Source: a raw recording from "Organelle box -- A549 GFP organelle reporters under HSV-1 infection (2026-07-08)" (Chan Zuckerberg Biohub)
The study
Live A549 human lung adenocarcinoma cells, each well carrying one GFP-tagged organelle marker, are left uninfected or infected with mCherry-tagged herpes simplex virus 1 (HSV-1) at MOI 3 and imaged by spinning-disk confocal.

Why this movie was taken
It is one field of many in a systematic collection, not chosen for what it shows. For this marker there are 32 infected fields (wells B2, C2) and 18 uninfected fields (A2, D2). This field is infected. Top left: GFP-TOMM20, mitochondrial outer membrane, as a maximum projection that may not span the cells' whole depth. Top right: label-free phase reconstructed from brightfield, one plane. Bottom left: the virus's mCherry, which fills infected cells, one plane. Bottom right: Hoechst (DNA), one plane. There are 7 frames, at 0, 3, 6, 9, 12, 15 and 18 h after virus was added; 0.351 µm per pixel. Cells can move, divide or detach unseen between frames. Fluorescence is shown with gamma 0.7 and fixed contrast; the brightest parts can saturate. Bleaching, drift and focus are uncorrected. Fields of one well may overlap and are not independent replicates.

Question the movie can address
What, if anything, happens to mitochondria, cell shape, nuclei and viral mCherry over 18 h after HSV-1 is added, and does it differ from uninfected fields?

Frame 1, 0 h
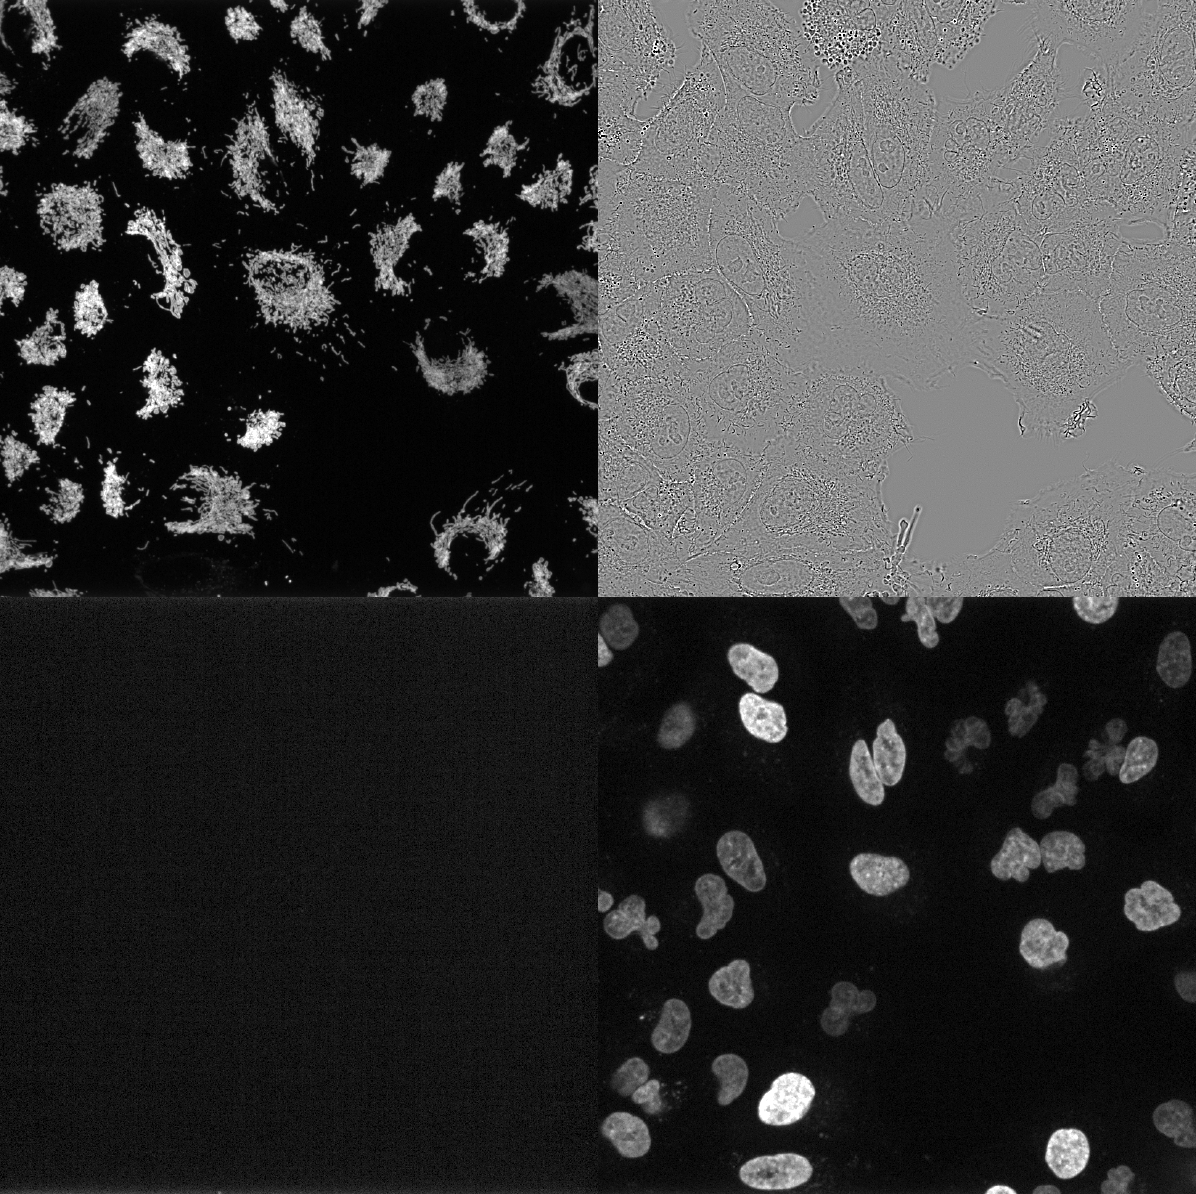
These A549 cells are flat, spread epithelial cells whose mitochondria are marked at the outer membrane by GFP-TOMM20, a receptor of the protein import machinery. Mitochondria normally divide, fuse and travel along microtubules, so their layout reports both organelle health and the state of the cytoskeleton. HSV-1 is known from other work to deliver its DNA to the nucleus, express genes in waves, replicate there in compartments that push host chromatin aside, and remodel microtubules. The movie asks whether mitochondria and nuclei change as viral mCherry rises.

At virus addition, no cell has mCherry above background, as expected before viral gene expression. The cells are adherent, with broad thin margins around an open gap. Most gather their mitochondria beside or around the nucleus, often as a crescent, with short rods and threads reaching outward. A few cells already hold swollen or ring-like mitochondria, and one near the lower edge has almost no GFP, probably from low marker expression.

Many nuclei are lobed or segmented while others are smooth ovals with several chromatin-poor patches, probably nucleoli. This irregularity precedes any possible viral effect, perhaps reflecting faulty earlier divisions, so neither lobed nuclei nor perinuclear mitochondria can later count as infection signs by themselves.

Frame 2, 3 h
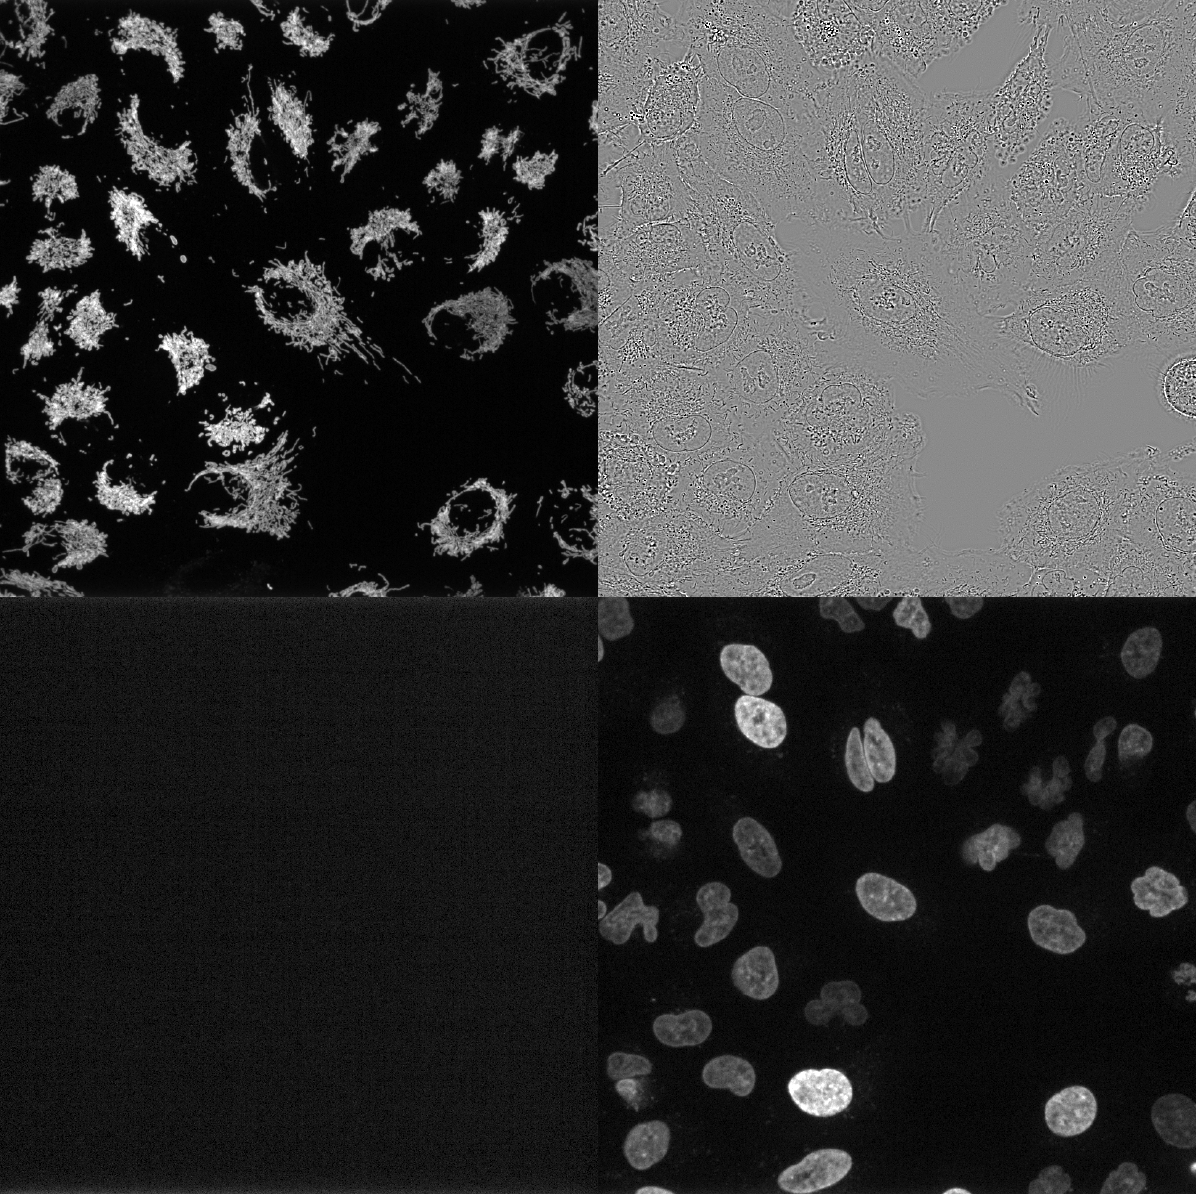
Three hours in, the cells still show no mCherry above background, so any infection is too early for this reporter to reveal. Viral entry and immediate-early expression may be under way unseen.

The cells are mainly moving and reshaping. The central cell elongates, its mitochondria clear from over the nucleus into a surrounding ring, and long threads extend from one side toward the gap, probably along microtubules. The large cell below it also extends longer threads, and a neighbour loses most of its swollen rings. This suggests ongoing fusion, elongation and transport rather than fragmentation, although short rods persist elsewhere. Recovery from handling could contribute as much as any viral effect.

At the left, one compact mitochondrial mass over a blurred nucleus is replaced by two masses with two small nuclei, probably a division between frames. A cell at the right edge has rounded, with patchy DNA, perhaps entering mitosis or detaching. Other nuclei keep their lobed or oval forms, with no clear chromatin displacement to the rim.

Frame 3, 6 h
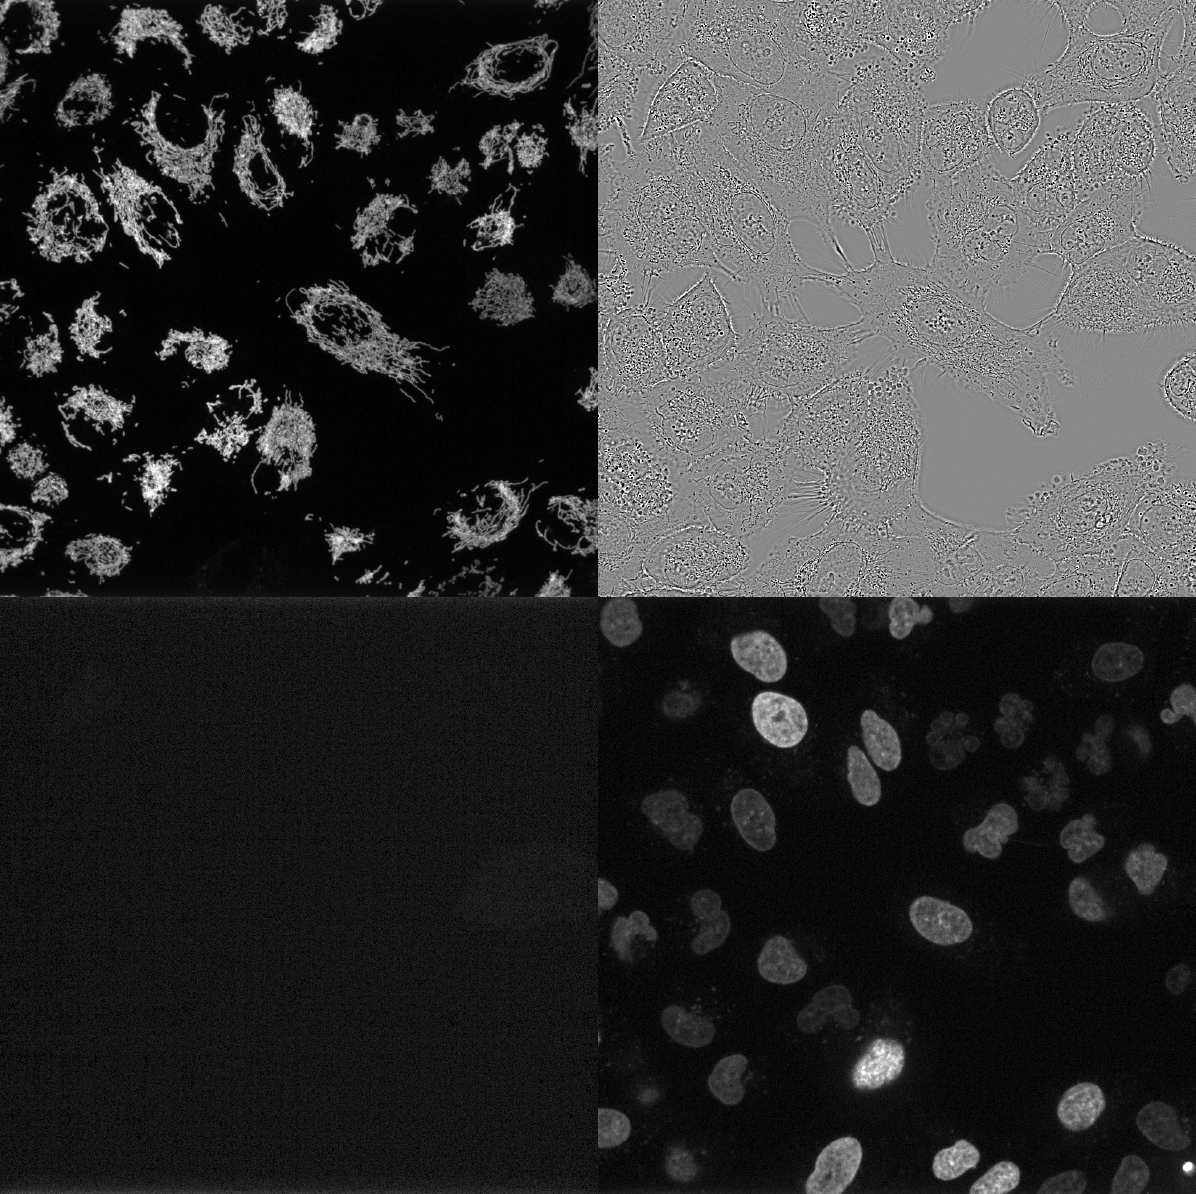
The first viral mCherry now rises just above background in two places, a broad body near the right edge and a fainter cell at upper left, so viral gene expression has probably begun there. The broad body holds two nuclei and two separate mitochondrial masses under equally bright mCherry. Those nuclei belonged to two neighbouring cells at 3 h, each with its own mitochondrial crescent, so the pair has probably fused, though one cell lying over the other is possible. Both compact their mitochondria, but mCherry-negative neighbours do so too, so infection is not yet separable as the cause.

Cells are beginning to retract more widely: gaps and thin strands open between neighbours, and one elongated cell near the upper gap has rounded. The large cell beside the gap draws its mitochondrial threads inward and its nucleus becomes smaller. The central cell instead keeps long, aligned threads, arguing against general fragmentation. Uninfected fields spread into their gaps over the same hours, so early viral remodelling of adhesion or the cytoskeleton is more likely than ordinary motility.

The right-edge cell remains round, making a normal, brief mitosis less likely. At the left, the two masses seen at 3 h are one mitochondrial ring around two touching nuclear bodies, so if the cell divided, its daughters did not stay apart.

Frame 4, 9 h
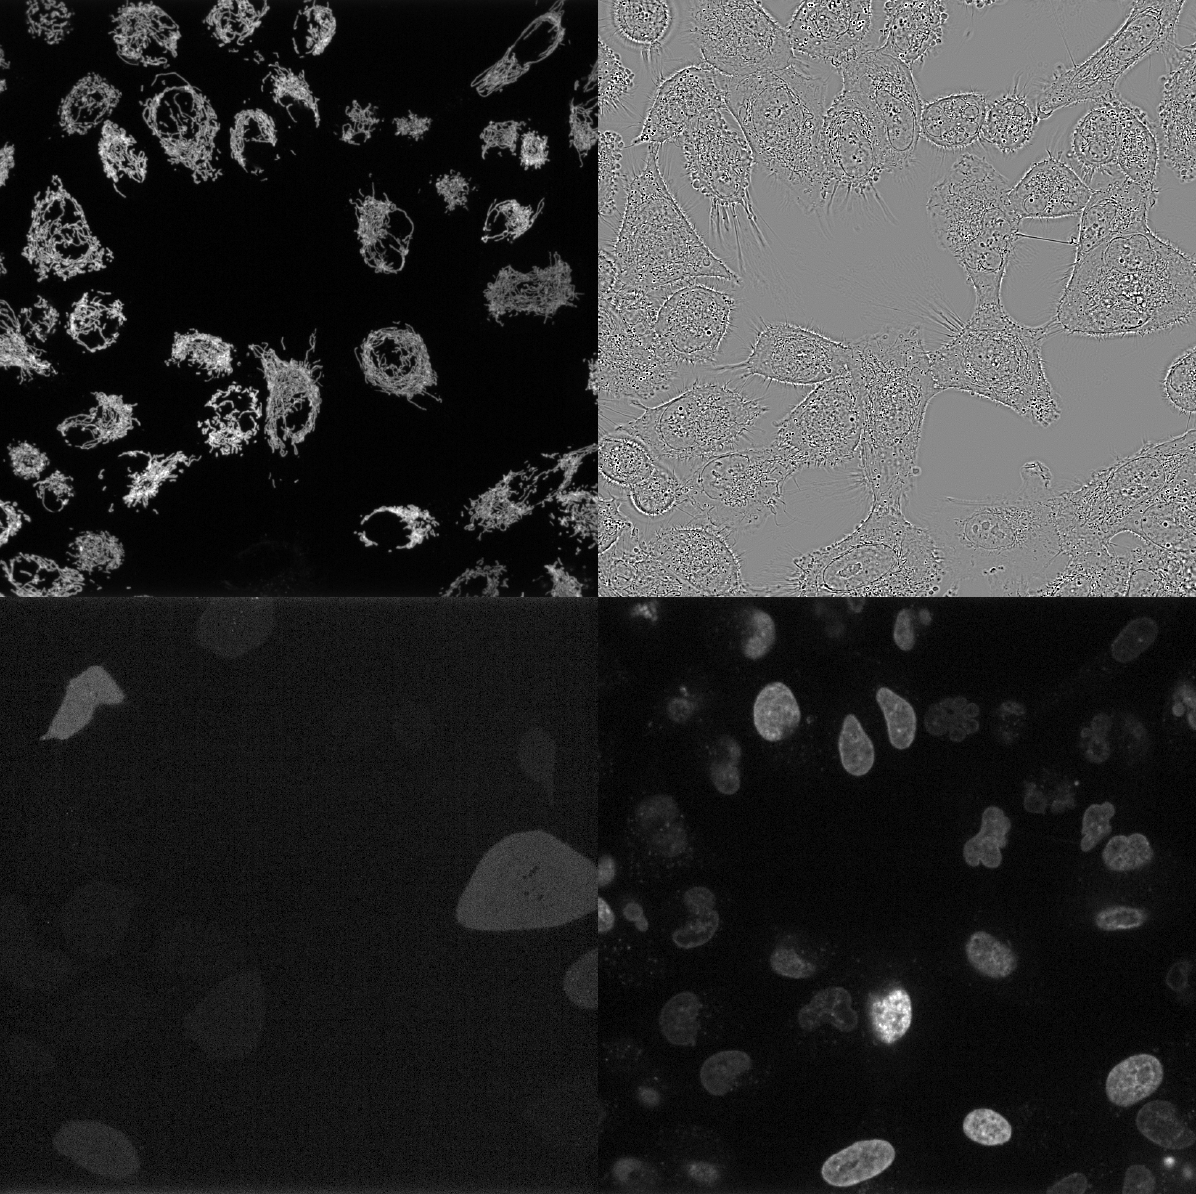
Viral gene expression is now clear but uneven. The two places first positive at 6 h have brightened strongly, and several other cells show weaker mCherry, so cells probably entered infection asynchronously or received different viral doses. The persistently round right-edge cell is now positive too, which favours infection-associated rounding over mitosis, although it rounded before mCherry was detectable.

In the large right-hand positive body, the two mitochondrial masses have joined into one network between the two nuclei, and mCherry is even across both. Two formerly separate cells therefore now very probably share one cytoplasm. HSV-1 glycoproteins gB, gD and gH/gL can drive such cell-to-cell fusion (PMC8472851), though it is reported to be rare in HSV-1 infections (PMC5962101).

Across the field mitochondria reach their most continuous state, with long threads and open loops replacing many short rods, so fusion or elongation prevails over fission. Uninfected fields show no such shift. A weakly positive cell with a lobed nucleus is an exception, with short, thick mitochondria that were already clumped at 6 h.

The monolayer loosens: cells withdraw on both sides of a new central opening, leaving retraction fibres where adhesions lag behind the cell body. The central cell, without clear mCherry, shortens and wraps its long mitochondria around its nucleus, so this gathering need not involve fragmentation or detectable infection.

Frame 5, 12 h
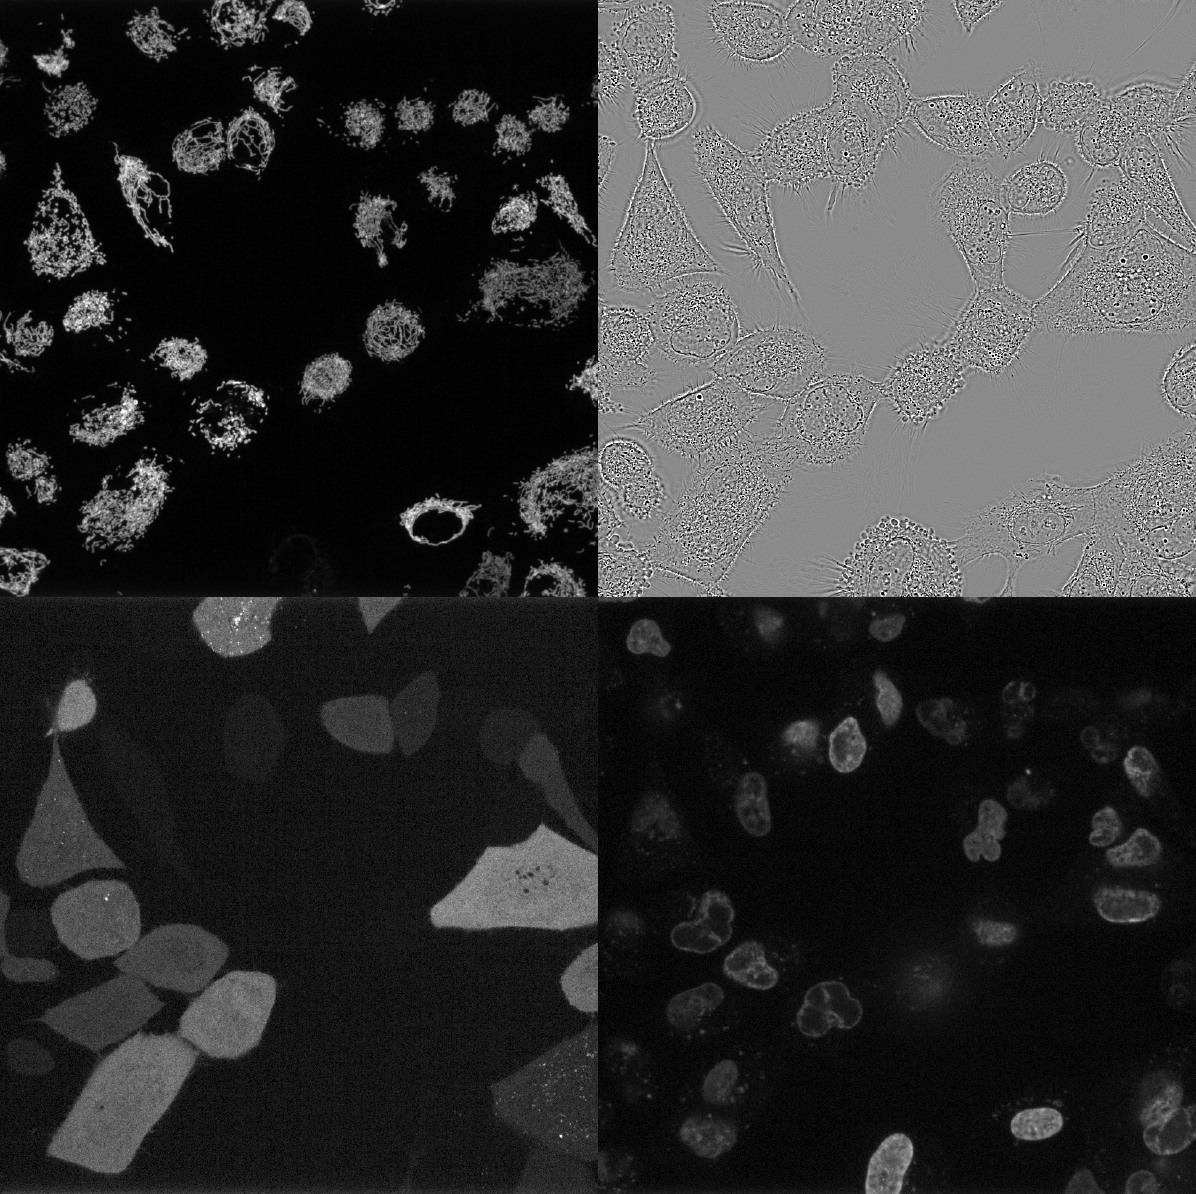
Viral gene expression has spread asynchronously through much of the field, with the steepest rise in the lower-left group, whose cells were mostly faint or dark at 9 h and are now clearly mCherry-positive. One rise there is probably cell fusion: a positive oval cell and its dark neighbour, separate at 9 h, are now one large body with two nuclei, even mCherry and one shared mitochondrial network. The dark partner may thus have gained mCherry by mixing rather than by its own expression. mCherry puncta in a few cells could be viral assemblies or vesicles.

Nuclei in this group now show chromatin thinned inside and concentrated along rims and lobe borders, most clearly in three neighbouring positive cells. This fits expanding viral replication compartments, although lobing, and one hollow-looking nucleus, came earlier. The lobed nucleus of an mCherry-dark cell near the central gap stays more even.

Several positive cells, including the triangular one at the left, now hold mostly short mitochondrial rods, suggesting that the lengthening seen at 9 h has reversed toward more fission or less fusion. The bright two-nucleus right-hand body keeps a filamentous mass, so fragmentation does not simply follow mCherry level.

Retraction also continues in mCherry-dark cells: the central cell coils long threads into a ball, and its lower neighbour contracts, its nucleus leaving focus, probably as it thickens.

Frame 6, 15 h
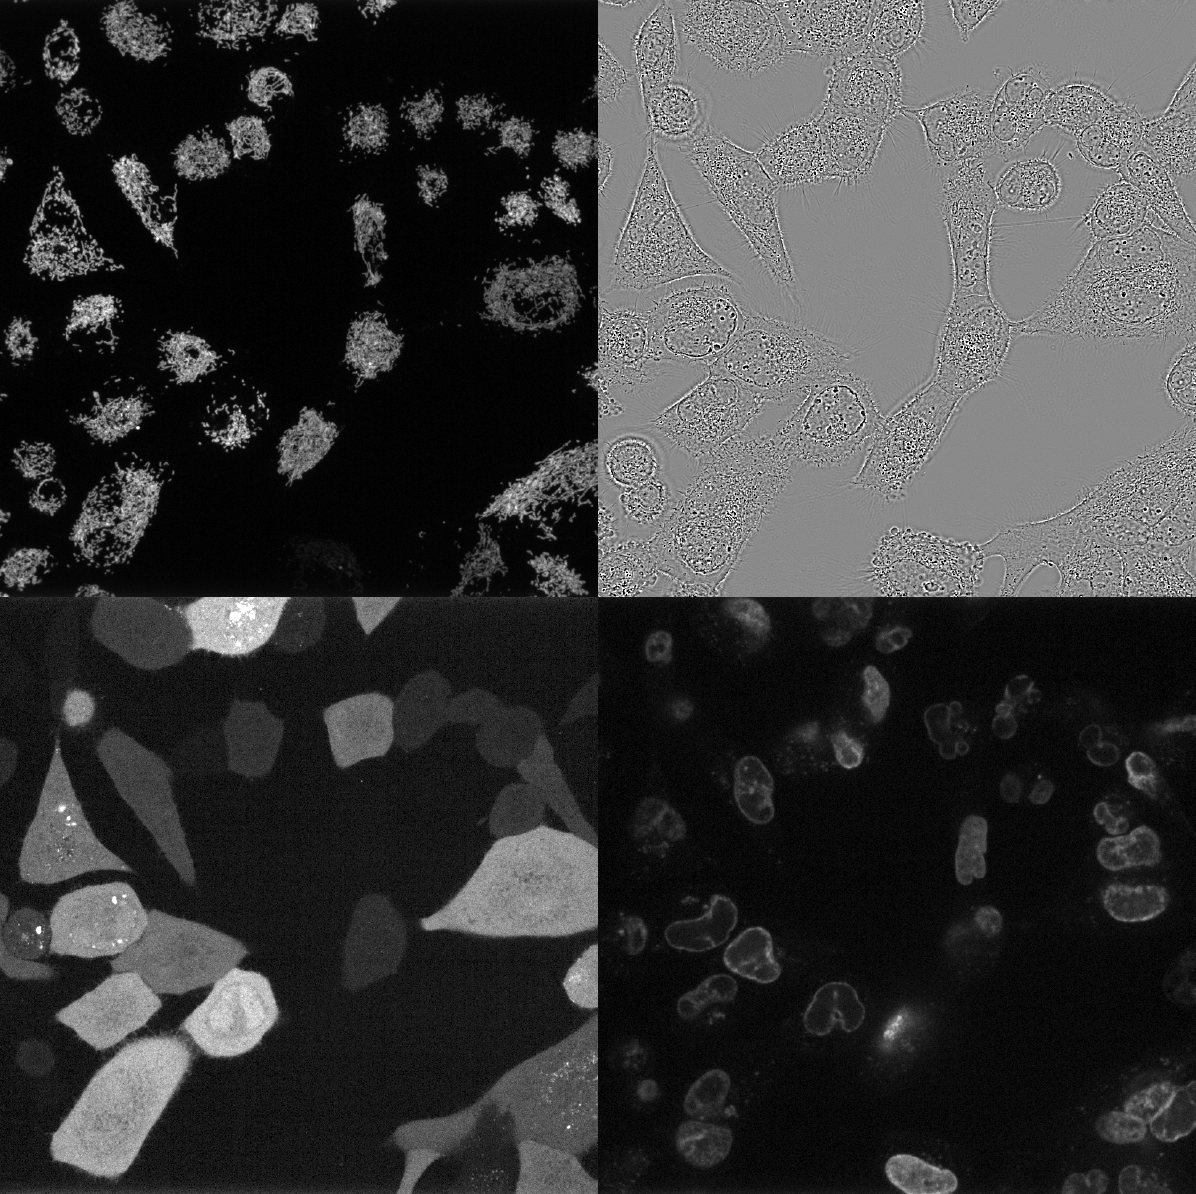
Viral gene expression keeps recruiting new cells while early-positive cells move deeper into infection. The central cell, dark at 12 h, is now weakly mCherry-positive, so its earlier mitochondrial gathering may have accompanied undetected infection. Its lower neighbour stays dark and has elongated again, so retraction is reversible.

At lower right another cell has probably fused. At 12 h it was mCherry-dark, with one nucleus inside a tight mitochondrial ring beside a positive cell holding two nuclei. Now its thin lamella carries the same mCherry level as that cell, the ring is gone, and three nuclei lie together. Overlap is a less likely alternative.

In the lower-left group, nuclei now have nearly empty interiors and thin chromatin rims, and the trilobed nucleus has opened into one heart-shaped space. Uninfected nuclei at this time keep even chromatin. This fits viral replication compartments enlarging and merging, though focus may contribute. In the heart-shaped cell mCherry is now brighter over the nucleus, and mitochondria cluster in the darker notch between its lobes.

The elongated upper-left cell and a weakly positive cell near the upper gap replace long threads or loops with denser, shorter rods as mCherry rises, strengthening the case for fragmentation, although crowding could hide threads. The two-nucleus right-hand body keeps filaments, now ringed. Larger mCherry clusters in several cells could be viral assemblies or vesicles.

